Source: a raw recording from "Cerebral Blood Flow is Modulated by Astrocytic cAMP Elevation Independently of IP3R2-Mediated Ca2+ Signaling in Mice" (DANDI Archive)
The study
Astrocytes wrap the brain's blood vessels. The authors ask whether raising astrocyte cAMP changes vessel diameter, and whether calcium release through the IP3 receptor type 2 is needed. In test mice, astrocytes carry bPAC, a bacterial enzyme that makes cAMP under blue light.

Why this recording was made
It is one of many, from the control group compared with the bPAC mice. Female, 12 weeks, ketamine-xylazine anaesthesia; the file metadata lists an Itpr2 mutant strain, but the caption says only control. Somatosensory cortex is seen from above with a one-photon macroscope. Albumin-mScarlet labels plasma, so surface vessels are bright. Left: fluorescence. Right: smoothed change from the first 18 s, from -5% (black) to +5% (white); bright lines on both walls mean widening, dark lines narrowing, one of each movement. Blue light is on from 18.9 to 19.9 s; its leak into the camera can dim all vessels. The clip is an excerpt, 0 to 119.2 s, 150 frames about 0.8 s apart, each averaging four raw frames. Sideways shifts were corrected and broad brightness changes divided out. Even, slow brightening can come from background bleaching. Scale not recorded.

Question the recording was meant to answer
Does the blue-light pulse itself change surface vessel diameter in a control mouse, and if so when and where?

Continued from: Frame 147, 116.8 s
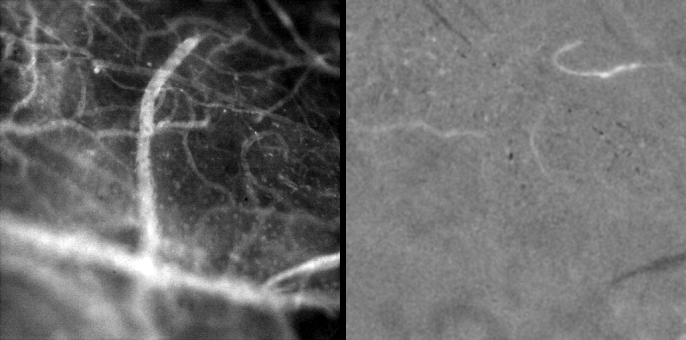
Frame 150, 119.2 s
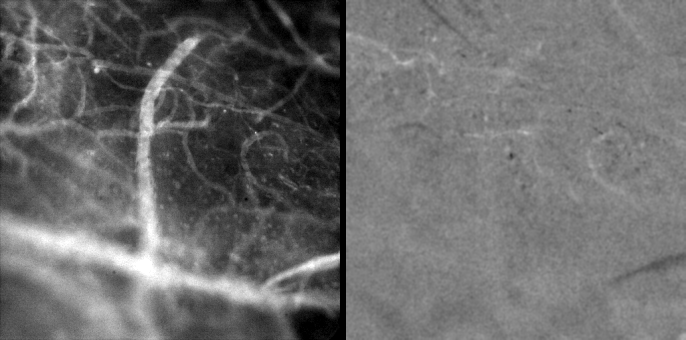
Plasma-rich blood is probably washed out of the fine network, and the shared pathway then begins to fill again. The loop beyond the thick branch's tip clears within 0.8 s, faster than muscle would be expected to reconstrict, so passing contents explain its filling better than widening. In the winding vessel, brightness shifts toward the lower end by 117.6 s and is gone by 118.4 s, suggesting flow away from the transverse vessel.

After that near-quiet frame, several paths brighten faintly together at 119.2 s: the long thin vessel near the thick branch and its upper daughter, the connecting limb, the transverse vessel's crossing at the thick branch, and the hooked vessel, while the outer transverse vessel darkens slightly. These are largely the vessels of the 112.8 s event, so another shared flow shift may be starting, but the excerpt ends here.

The trunk and thick branch keep their widths within about 0.7% of baseline late in the recording, 99 s after the pulse, so this control shows no evident light-driven change in diameter, though small changes in single-band vessels cannot be excluded. The tributary has lost about 6% of its signal at a steady rate, with its width within about 0.5% and no measurable shift, so slow label loss is likelier than narrowing or drift.

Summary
Cortical arterioles set flow through smooth-muscle tone, and venules drain it. Albumin-mScarlet labels plasma and red cells exclude it, so vessel brightness can follow blood content as well as calibre. The trunk and thick branch, probably veins, kept their widths within about 0.7% throughout. The fine network fluctuated before any light: at 3.2 s the long thin vessel brightened while the transverse vessel darkened, and brightness passed the fork by 4.0 s. Plasma-rich and red-cell-rich blood moving along the vessels probably explains this. During the pulse, at 19.2 s, nearly every vessel dimmed together at unchanged width, then recovered by 20.0 s, as camera leak would. The shared pattern was present at 20.0 s and largely recurred at 45.6 and 104.8 s, with weaker forms at 24.0, 64.0 and 112.8 s, each clearing within a few seconds; a different set of vessels switched at 98.4–99.2 s. Between these episodes, local filling came and went, for example in the loop at 72.8 and 116.8 s. A deeper curved vessel beyond the trunk was dark from 36.8 to 44.0 s and again from 100.0 s. A tributary of the trunk faded steadily, starting before the pulse.

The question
Within this recording, no: I saw no diameter change attributable to the pulse. Dimming at 19.2 s filled whole vessels without changing their width, and the trunk and thick branch showed no paired wall lines afterwards. In a bPAC mouse from the same study, paired wall lines appeared within about 7 s and widths rose by 4 to 6%, so a response of that size would have been visible. The fine-vessel pattern at 20.0 s also occurred without light at 3.2 s, and again at 45.6 and 104.8 s. In a second pulse recording of the same field in this mouse, the pattern came at 23.2 and 43.2 s instead, so it is not locked to the pulse, although an episode followed within a few seconds both times and a loose link cannot be excluded. The tributary's fading began before the pulse, kept a similar rate in both recordings, and involved less than about 0.5% width change here. Small changes remain possible in fine vessels, where both walls merge into one band. Two pulses in one animal cannot settle this.

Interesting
1. The fine network switches repeatedly, at irregular intervals, into nearly the same pattern (3.2, 20.0, 45.6, 104.8 s; weaker at 64.0 and 112.8 s). Breathing, heartbeat irregularity or upstream arteriolar tone could redistribute flow and red cells. The recurrence is clear; its cause is not. Recording respiration, ECG and labelled red cells together, without light, would test this.

2. Plasma-rich blood travels through the long vessel's fork into its daughters (4.0, 46.4, 105.6 s), while in the transverse vessel it repeatedly moves outward from the thick branch (24.8–25.6, 26.4–27.2, 71.2–72.8 s), and the winding vessel often takes the opposite content at their meeting point, as uneven red-cell splitting at a diverging branch would produce (PMC7571285). These fine vessels come into focus at a different depth from the trunk, so some may be meningeal rather than cortical. I am moderately confident of direction; 0.8 s sampling limits speed. Fast line scans and an artery label would test it.

3. The tributary lost about 6% of its signal by the end, at a steady rate and nearly constant width, while the trunk did not. Bleaching of poorly exchanged label or a slow haematocrit change could explain it; which one is unknown. Imaging without the pulse and at lower light would separate these.

